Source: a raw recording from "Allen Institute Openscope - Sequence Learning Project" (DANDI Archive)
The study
Head-fixed mice on a running wheel passively watch three 2 s greyscale natural movie clips (A, B, C) before, during and after training on the fixed sequence A-B-C, while two-photon microscopy images four visual cortical areas at two depths each. The collection was made to ask whether cortical neurons come to predict a learned sequence, and whether this is common to several areas.

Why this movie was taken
It samples the random-order block (clips and grey screen) after 500 A-B-C repeats, in awake male mouse 680787 (102 days; two earlier training sessions), 65 min into the session. Area PM, 167 µm deep; GCaMP6f in upper-layer excitatory neurons (Cux2-CreERT2;Camk2a-tTA;Ai93) brightens when a cell fires. Left: fluorescence, fixed contrast. Right: same field, dF/F against each pixel's median in this clip, 0 to +25%; flickering speckle is noise. 142 frames, 0 to 59.26 s, about 0.42 s apart, each averaging 4 raw frames; 1.19 µm pixels; smoothed, motion-corrected by the authors. Stimuli change every 2 s from 0.8 s (C, C, grey, B, A, grey...). Recorded running speed is 0 throughout.

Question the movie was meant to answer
Which cells, if any, change in brightness during the clip, when, and does this relate to the clip or grey screen shown?

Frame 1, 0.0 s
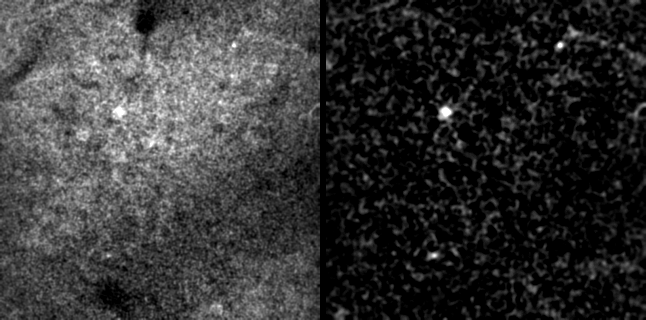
These are layer 2/3 excitatory neurons of PM, a higher visual area that receives input from primary visual cortex and other sources. When such a neuron fires, calcium enters through voltage-gated channels and binds GCaMP6f. The indicator brightens within tens to hundreds of milliseconds and decays over several hundred more, so each 0.42 s frame blurs individual spikes into recent activity. Upper-layer cells elsewhere in visual cortex typically fire sparsely. The experiment asks whether 500 A-B-C repeats have left these cells responding to particular clips, or to violated expectations, now that the order is random; one short segment can offer only hints.

At this moment the population is mostly quiet. Resting fluorescence from somata and neuropil forms a diffuse haze, interrupted by dark vessels or their shadows and by small dark spots that are probably weakly labelled cell bodies or nuclei. One soma-sized neuron, left of centre in the upper half, stands well above its own median, so it has probably just fired, perhaps in a burst. Two smaller spots and a curved structure at the edge of the field are also raised, and may be dendrites or partly sectioned cells. The screen has been grey for 1.2 s, so no clip is driving this activity, and spontaneous firing is the simplest reading.

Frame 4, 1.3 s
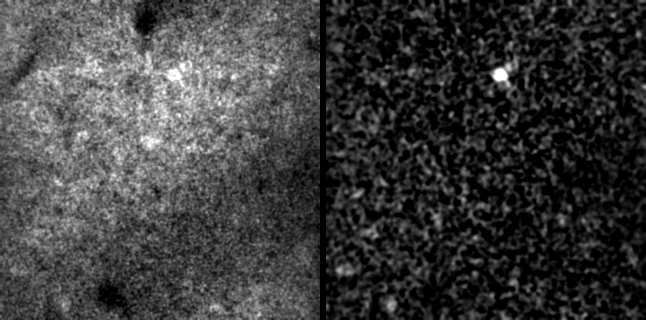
A layer 2/3 neuron in the upper middle of the field, quiet through 0.8 s, has probably just fired a burst: by 1.3 s its soma stands far above its own median. A fainter signal beside it may be an adjoining cell or its own processes. The diffuse background across much of the field also rises, by about 9%, probably reflecting calcium in many axons and dendrites as PM receives input.

Clip C replaced grey at 0.8 s, so the roughly half-second timing fits a response to its onset or early content. Spontaneous firing or an arousal change could also contribute. Stray screen light is an unlikely source of the background rise, because the frame that begins at the onset is no brighter than the one before. C is shown again from 2.8 s, so a repeat would strengthen the link.

The earlier neuron falls from strongly raised to faint by 0.4 s and to baseline by 0.8 s. That suits GCaMP6f, whose half-decay in vivo is about 0.14 to 0.35 s [PMC4177405].

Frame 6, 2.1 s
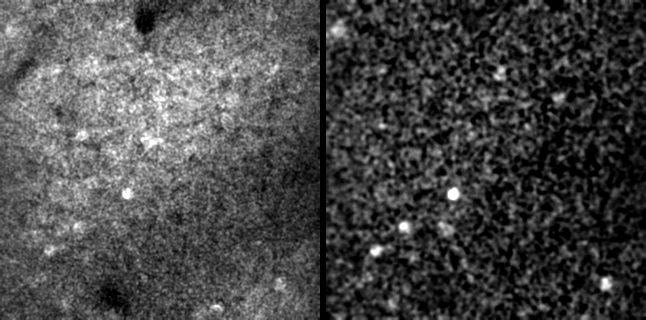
Different PM neurons are firing at different moments as clip C plays, rather than one group staying active. The upper-middle neuron has mostly faded by 1.7 s, when a single soma in the lower left lights up strongly. By 2.1 s that cell has dimmed but is still raised, and at least three others have joined: the brightest between it and the centre, one further toward the lower left, and one in the lower right. The upper-middle cell remains weakly raised.

Each cell may be driven by particular content of C about 0.9 to 1.3 s after onset. In primary visual cortex, natural movies evoke this kind of sparse, well-timed episode in single cells [PMC8397750]. Spontaneous firing remains possible. The background rises with them, to about 14% above its level before C, so input to the neuropil has probably grown too. If C drives these cells, the same ones should fire in the same order after 2.8 s.

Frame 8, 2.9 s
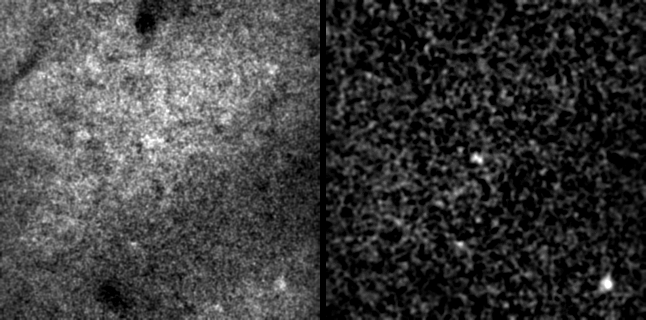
The neurons recruited late in clip C fall silent at different rates, which favours separate firing histories over one shared cause. The brightest cell is still clearly raised at 2.5 s and near baseline by 2.9 s, a gradual fall expected as calcium is cleared and GCaMP6f releases it. The two lower-left neurons fade faster, one close to baseline by 2.5 s while the other remains only faintly visible. The lower-right neuron instead stays bright through 2.9 s, so it probably kept firing rather than decaying from one brief burst.

A neuron near the centre joins by 2.5 s and is still raised at 2.9 s, so its rise precedes the second C at 2.8 s and cannot be a response to that onset. A small spot below it, new at 2.9 s, may be a process or a partly sectioned cell. It comes too close to the onset to assign. The diffuse signal has also dimmed slightly, consistent with less neuropil activity. The test of whether C recruits the same cells is still to come.

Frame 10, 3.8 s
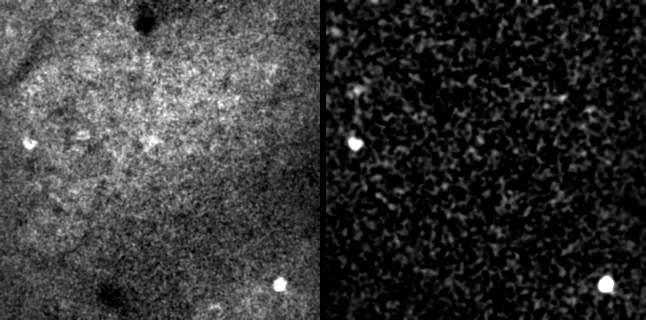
The second presentation of C is recruiting a different set of PM neurons from the first, which weakens the simple idea that C drives these cells in a fixed order. The upper-middle neuron, active about 0.5 s into the first C, stays silent at 3.4 s, and the lower-left soma that fired about 0.9 s in is silent at 3.8 s. The diffuse background does not repeat its rise either. Adaptation to an immediate repeat, trial-to-trial variability or spontaneous firing in the first C could each explain this.

Instead, a neuron near the left edge switches on by 3.4 s and brightens further by 3.8 s, with a fainter patch above it that may be a neighbour or process. The lower-right neuron brightens sharply at 3.8 s, so it is firing anew, on top of activity that began before this clip. The central neuron is near baseline by 3.4 s. The cells that joined at 2.1 s remain to be tested around 4.2 s.

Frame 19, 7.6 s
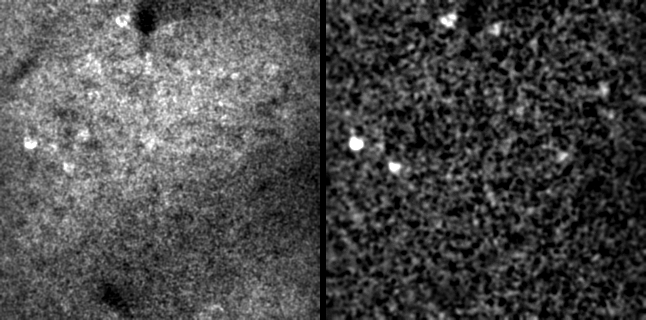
The PM population falls almost silent during grey screen and fires again with clip B, the clearest sign so far that visual input drives this activity. Late in the second C, at 4.2 s, at least five somata are raised, including an upper-middle neuron, one left of centre and one below it. The last is the brightest cell of 2.1 s, now firing 1.4 s into C against 1.3 s the first time, so part of the late-C response repeats. By 5.0 s, just after grey begins, only a small lower spot stands out, and from 5.5 to 6.7 s no cell does.

The left-edge neuron starts to rise at 7.1 s, 0.3 s into B, and is bright at 7.6 s. It was also active 0.6 to 1.0 s into the second C, so it is not selective for C; shared image features or a general onset response could explain both. A nearby soma and a ring-shaped one beside the upper vessel join, the ring reflecting GCaMP6f excluded from the nucleus, and a fainter soma rises on the vessel's other side. The diffuse signal climbs over two frames to about 20% above grey. One grey period cannot rule out coincidence.

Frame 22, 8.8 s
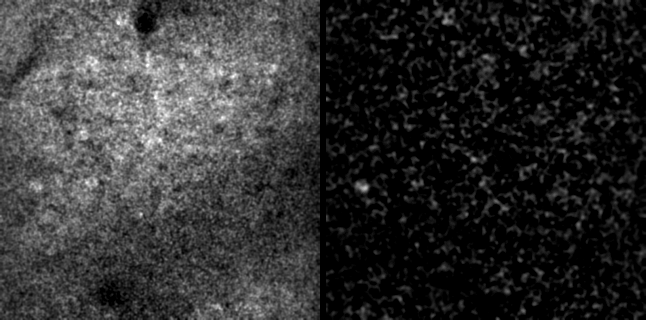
PM neurons take turns firing through clip B, as they did in C, then nearly all fall silent as B gives way to A at 8.8 s. The left-edge neuron is back near baseline by 8.0 s and its neighbour fades more slowly, while the ring-shaped cell beside the vessel brightens strongly and stays high through 8.4 s, so it probably kept firing. A neuron below centre joins at 8.0 s, and at 8.4 s a different soma lights up between the first two, with a fainter one just below. This staggering suggests cells driven by different moments of B, though a single showing cannot prove it.

At 8.8 s that fainter left cell stays raised, the vessel-side cell is only faintly so, and the diffuse signal drops by about 13% across the whole field. A loss of neuropil input is the simplest reading, because vessels and resting somata keep their usual appearance. The clip itself did not go blank, so either the last images of B or the first of A drive PM weakly. This frame is too close to A's onset to judge its response.

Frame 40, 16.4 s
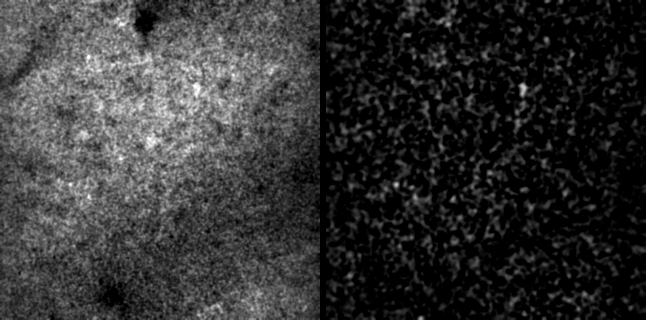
PM neurons fire in turn through clip A and fall quiet in grey, strengthening the link between visual input and this activity. A left-hand neuron and one near the centre light up at 9.2 s, 0.4 s into A. The central cell stays bright to 10.1 s, so it probably keeps firing, while a ring-shaped soma at the upper edge flashes at 9.7 s and an upper-left one rises at 10.1 s. A strong upper-right neuron follows at 10.5 s, 1.7 s into A, and is still bright at 10.9 s with a lower-left cell, just after grey begins. From 11.3 to 12.6 s no cell stands out and the diffuse signal falls to its lowest, as expected if neuropil input has fallen.

The next clips recruit few cells. In C, from 12.8 s, only an upper-left neuron rises, at 13.0 to 13.4 s, and none of the earlier C cells responds. In B, from 14.8 s, a ring-shaped soma at the upper edge fires at 15.6 s and an upper-right cell rises weakly at 16.4 s. The same clip can therefore drive very different numbers of cells, so silence alone does not mark grey.

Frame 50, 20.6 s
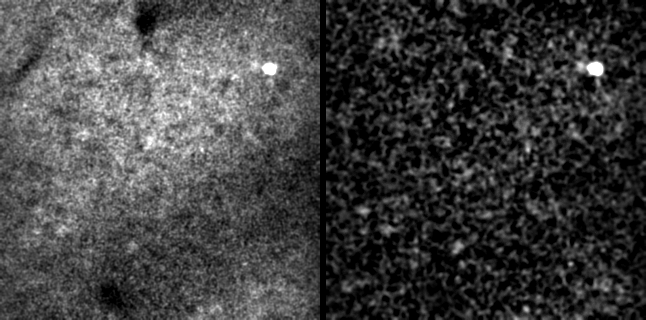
PM neurons fall quiet in grey and then repeat part of their earlier sequence when clip A returns. No soma stands out from 16.8 to 18.5 s, the whole grey period, and the diffuse signal is very low at 17.2 and 17.7 s. It recovers a little by 18.5 s, before A begins at 18.8 s, so neuropil activity can drift without a change of stimulus; arousal is one possible cause.

At 19.3 s, 0.5 s into A, the neuron near the centre fires again, as it did from 0.4 s into the previous A, together with one left of it and one at lower left. At 19.8 s the ring-shaped soma at the upper edge fires 1.0 s into A, against 0.9 s before. A left-edge cell takes over at 20.2 s, and at 20.6 s the strong upper-right neuron fires 1.8 s into A, against 1.7 s before. Three cells have thus fired in the same order and at nearly the same delays in two showings, which is hard to explain by chance and fits neurons driven by successive moments of the clip. Other cells fired in only one of the two.

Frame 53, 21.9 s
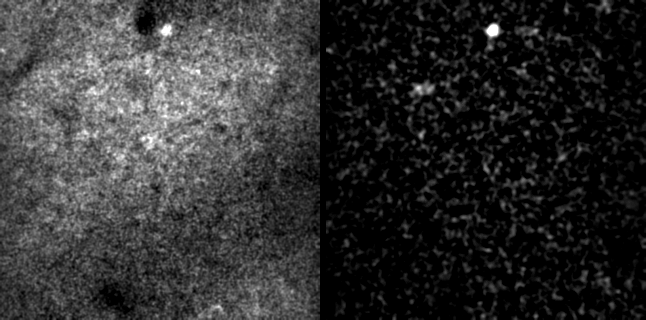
PM neurons continue to fire in turn as A gives way to B at 20.8 s. The upper-right neuron is still bright at 21.0 s and much fainter by 21.4 s, a fall that fits calcium clearance after its late-A burst. An upper-left neuron lights up at 21.0 s, is still partly raised at 21.4 s and has faded at 21.9 s. Its rise is too close to the switch to say whether A or B drove it.

By 21.4 s, 0.6 s into B, a ring-shaped soma left of centre fires, then fades to a faint patch at 21.9 s, while a neuron beside the upper vessel rises and brightens further. This cell also rose, more weakly, 0.8 s into the first B, so B may drive it with variable strength. The bright ring-shaped neuron on the vessel's other side, which dominated the first B, stays silent, as does the left-edge neuron. Two showings of one clip can therefore share a cell and still look different.

The diffuse signal falls at 21.9 s even as the vessel-side neuron strengthens, so this cell's firing need not track overall neuropil activity.

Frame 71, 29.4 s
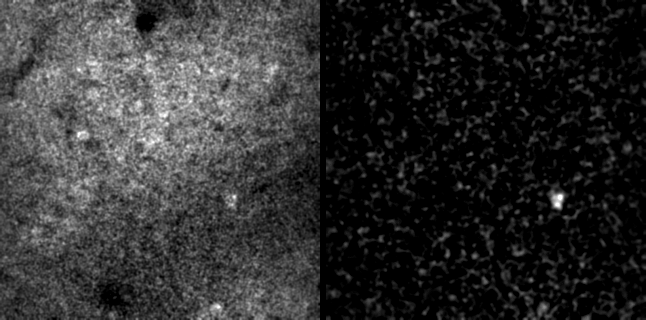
The PM population is silent through most of two consecutive grey periods, yet one neuron fires strongly in the middle of them, so some activity here is spontaneous. Late in B, at 22.3 s, the upper-left neuron of 21.0 s fires again with a left-hand cell. After grey begins at 22.8 s no soma stands out until 24.8 s, when that upper-left neuron lights up and brightens further at 25.2 s. Grey followed grey at 24.8 s, so no image change can explain it. A lower left-edge cell rises at 25.6 s; it lies apart from the neuron active in C and B, so it gives no support to a general onset response.

Clip A, shown at 26.8 and 28.8 s, recruits few cells. A neuron at the lower right edge is raised from 27.3 to 28.6 s while the diffuse signal rises modestly, and a different lower-right neuron fires at 29.4 s, 0.6 s into the second showing. The central, upper-edge and upper-right neurons that fired in both earlier showings of A stay silent, so their responses to this clip are not dependable from trial to trial.

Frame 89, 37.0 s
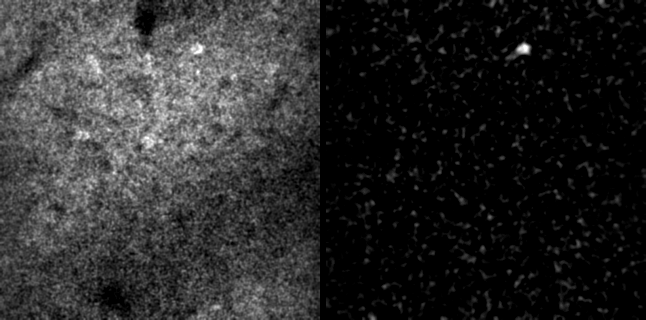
PM neurons fire in grey as well as in clips over this stretch, and the strongest group activity comes around the start of C at 34.8 s. A lower-left soma fires at 30.7 s, late in A, and fades into grey. An upper-left soma then fires at 31.5 and 31.9 s, about a second into grey, so probably spontaneously or as a delayed after-effect. B, from 32.8 s, drives no clear cell until 34.5 s, when a small one left of centre rises.

At 34.9 s several neurons are active together, including that cell, the central one and one in the upper right. A cell at the upper-left edge then rises and stays raised to 36.6 s, so it probably keeps firing. At 35.7 s, 0.9 s into C, a second upper-left neuron and the lower-left one join. This upper-left neuron is the faint patch seen 1.0 s into the second C, a matching delay.

C is shown again at 36.8 s, and at 37.0 s the same upper-right neuron fires strongly, with a faint extension that is probably a dendrite. Its timing after both onsets is alike, which fits an early-C response.

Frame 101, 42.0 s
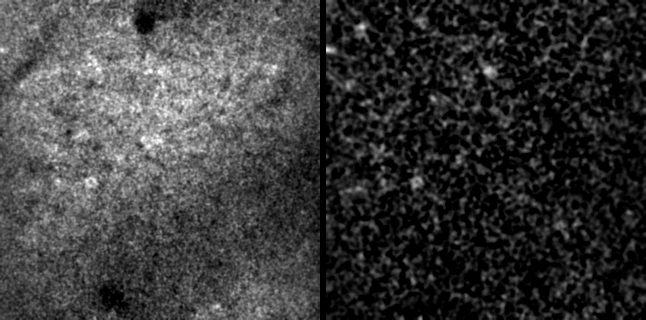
The PM population passes through a quiet spell although clips are on the screen, so silence here does not mean grey. The upper-right neuron is faint at 37.4 s and at baseline by 37.8 s, a fall that fits calcium clearance after a burst. No soma stands out clearly from 37.8 to 39.5 s, which covers the end of C and the start of B at 38.8 s, and the diffuse signal is low at 38.7 and 39.5 s. These two showings drive few of the sampled cells.

A neuron right of the upper middle fires at 39.9 s, 1.1 s into B, as the diffuse signal recovers, so that recovery belongs within B. At 41.2 s, 0.4 s into A, a soma left of centre and a small structure below the upper vessel rise. By 42.0 s an upper-middle neuron, a ring-shaped soma farther left and a spot at the left edge are moderately raised. The upper-middle neuron is the one that fired late in the second C, so it is not specific to A, and the cells that fired in the first two showings of A are silent.

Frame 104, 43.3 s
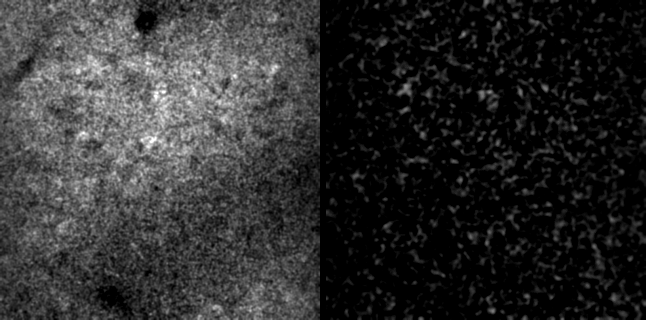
The PM population falls silent late in clip A and then one neuron fires alone as grey begins. The three cells raised at 42.0 s are near baseline by 42.4 s while the diffuse signal drops across the field. Their rises were modest, so calcium clearance explains the fade, and the shared fall fits lower neuropil input from the last part of A, which is still playing.

At 42.9 s an upper-left neuron has probably fired a short burst, with a faint extension that may be a dendrite, and it is near baseline by 43.3 s. A fall within one frame is expected of GCaMP6f after a few spikes. The rise comes just after grey replaced A at 42.8 s, so the end of A or spontaneous firing could explain it. It is the same cell that fired at 21.0 s and strongly between two grey periods at 24.8 to 25.2 s, which favours firing that needs no particular image. At 43.3 s no soma is clearly active, only weak patches near the noise.

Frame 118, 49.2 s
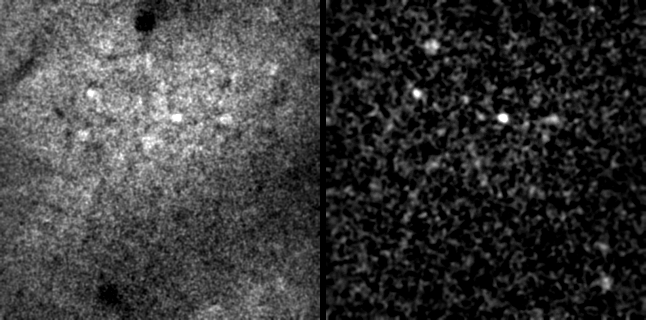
PM neurons go from silence in grey to staggered firing in B, then fire again before the next clip begins. No soma is clearly active from 43.3 to 45.0 s, nearly all of it grey. At 45.4 s, 0.6 s into B, a neuron left of the upper middle and one on the left fire strongly. The first is the ring-shaped cell that fired 0.6 s into the previous active B, at 21.4 s, so its delay repeats exactly at this sampling; the second fired 1.6 s into the first B. The left-hand cell is at baseline by 46.2 s while the other stays faint.

Grey returns at 46.8 s. A left-edge cell fires at 47.5 s, and at 48.3 s two neighbouring neurons above centre and a weaker one left of centre rise, all without an image. The lower of the pair stays bright at 49.2 s, spanning C's onset at 48.8 s, while its partner fades. Newly raised at 49.2 s are two upper-left somata, the lower of which also fired early in C at 13.0 s, with fainter cells to the right, one of them the lower-right neuron of the first two Cs. The diffuse signal is higher too, consistent with greater neuropil input.

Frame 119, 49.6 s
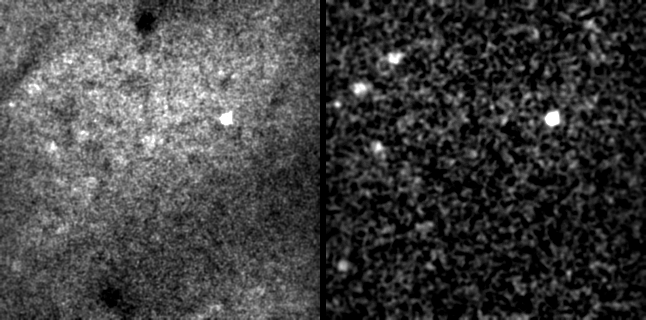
PM neurons have replaced almost the whole active group within one frame, 0.8 s into clip C, as expected if successive moments of the clip drive different cells. A neuron right of centre, only faintly raised at 49.2 s, is now the brightest in the field, so it has probably continued firing and built up calcium. Three somata in the upper-left and left part of the field, a small spot at the left edge and a weaker lower-left cell are newly raised.

One of the upper-left somata fired 1.0 and 0.9 s into two earlier showings of C, so its response to this clip now repeats at a steady delay for a third time. It has not fired in every C. The left-hand soma fired in two showings of B, so it is not particular to C.

The two upper-left somata of 49.2 s and the bright cell above centre have fallen to faint levels. Such a drop in 0.42 s suits GCaMP6f once spiking stops, and resting somata and vessels stay in register, so the exchange is best read as real firing.

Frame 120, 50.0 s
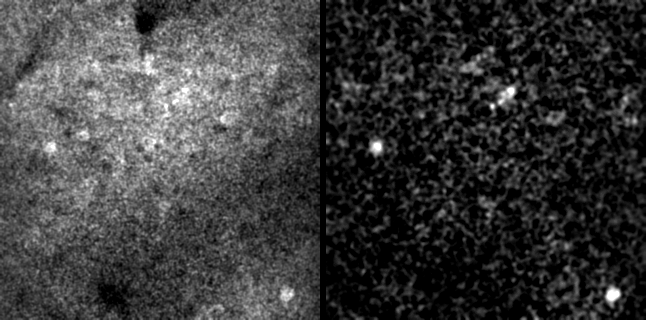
PM neurons keep handing activity on 1.2 s into clip C. The left-hand neuron, already raised at 49.6 s, brightens further and has probably kept firing, while a lower-right soma lights up strongly. A thin, oblique structure above centre also rises. It lies where the upper cell of the pair fired at 48.3 to 48.8 s, so it is probably that neuron, cut obliquely, or its dendrite, active again.

The three upper-left and left-edge spots and the weak lower-left cell return to near baseline. The brightest neuron of 49.6 s falls in one frame to a faint ring, the shape left by cytoplasmic GCaMP6f around a dark nucleus. Calcium clearance with no further spikes can account for this, since many isolated peaks in this field lose more than half their signal in one frame.

The lower-right soma is a close neighbour of the cell that brightened about 1 s into the second C, not the same one. Nearby neurons may share some input, but two such events cannot show it, and the earlier lower-right cell was only weakly raised this time.

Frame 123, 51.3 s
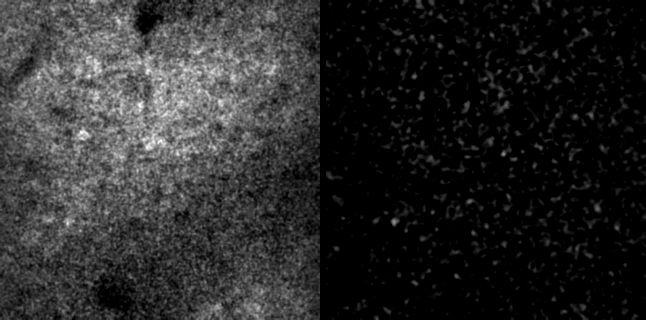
The PM population stops firing and clears its calcium, ending in silence half a second after grey replaces C at 50.8 s. The left-hand and lower-right neurons are both faint but still raised at 50.4 s and at baseline by 50.9 s. This stepwise fade in place is what GCaMP6f should show after a burst. The oblique structure above centre is nearly gone within one frame, as a brief dendritic or weak somatic signal would be.

Both somata had begun to dim before the change, so the end of the clip did not stop them; the drive was probably a brief moment within it. At 50.9 s only a weak spot near the centre rises, barely above noise. By 51.3 s the diffuse signal has dropped about 9% across the field, as in the earlier grey periods, so neuropil input has probably fallen with the loss of the image.

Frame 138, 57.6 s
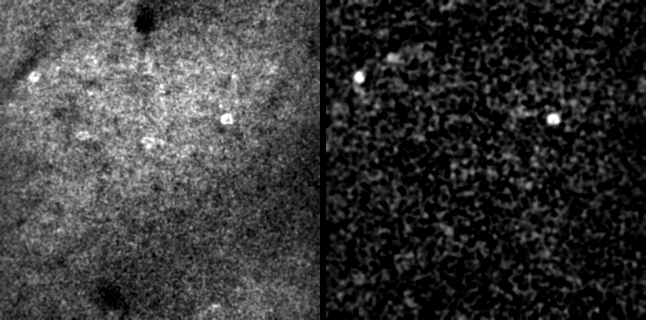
The PM population stays silent through grey to 52.5 s, then resumes firing in turn with clip A. A lower-left neuron and a weaker left-hand one fire at 53.0 to 53.4 s; the second also fired 0.4 s into the first A. By 54.6 s a soma below centre has probably fired a burst, and it stays bright at 55.1 s with an upper-left and a lower-left cell, just after grey begins at 54.8 s.

At 55.5 s no cell is active and the diffuse signal is low. Yet at 56.3 s, 1.5 s into the same grey, a ring-shaped soma beside the upper vessel, an upper-left one and a faint upper-right one are raised. This firing has no image to drive it, so grey reduces activity here without abolishing it.

After C begins at 56.8 s the upper-left neuron is silent at 57.2 s and fires anew at 57.6 s. A neuron right of centre joins it, 0.8 s into C, and is the bright cell of 49.6 s at the same delay; a weaker upper-left soma also matches that moment. Two cells repeating together fits a response to this part of C, and the diffuse signal rises.

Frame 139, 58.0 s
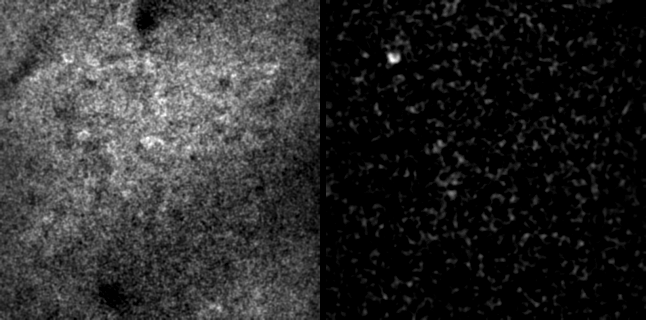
Activity in PM narrows to one neuron 1.2 s into clip C. An upper-left soma, only weakly raised at 57.6 s, brightens in place into a crescent, as expected when calcium builds up in cytoplasm around a nucleus that excludes GCaMP6f. It has probably fired more spikes. The same cell fired 0.8 s into the previous C, so its timing is similar but not fixed.

The brighter soma farther left and the neuron right of centre both drop to near baseline within one frame, while the background dims. A single burst ending in each can account for this, because GCaMP6f can lose most of its signal in 0.42 s and the resting somata and vessels stay in place.

The right-of-centre cell also faded at this delay in the previous C, so its rise and fall match in both showings. The left-hand and lower-right neurons active then are silent now. The clip therefore seems to recruit a few cells repeatedly and others only on some trials, a mixture that trial-to-trial variability would produce.

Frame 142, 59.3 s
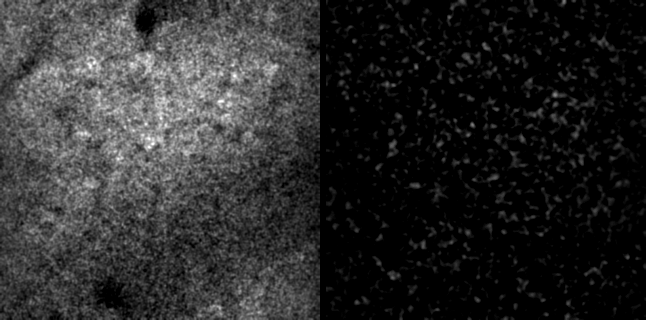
The last active PM neurons stop firing and the population ends in silence. The upper-left soma falls to a faint patch in the same place by 58.4 s and is near baseline by 58.8 s, a fast but stepwise fade that fits GCaMP6f after a short burst. A small spot below centre, weakly present at 58.0 s, sharpens at 58.4 s and then vanishes. It lies where the bright cell of 2.1 and 4.2 s fired, 1.6 s into C against 1.3 to 1.7 s then, so it may be a weak repeat of that response. A weak patch at the upper edge is the ring-shaped cell of 56.3 s, briefly active again.

The firing ended before A replaced C at 58.8 s, so that switch did not stop it. At 59.3 s, 0.5 s into A, no soma responds, so this clip again fails to drive these cells early.

Over the movie, individual cells fired briefly and in turn, more in clips than in grey. Several repeated at matching delays in two or three showings of one clip, but none in every showing, and some fired in grey. Whether training shaped any of this cannot be judged here.

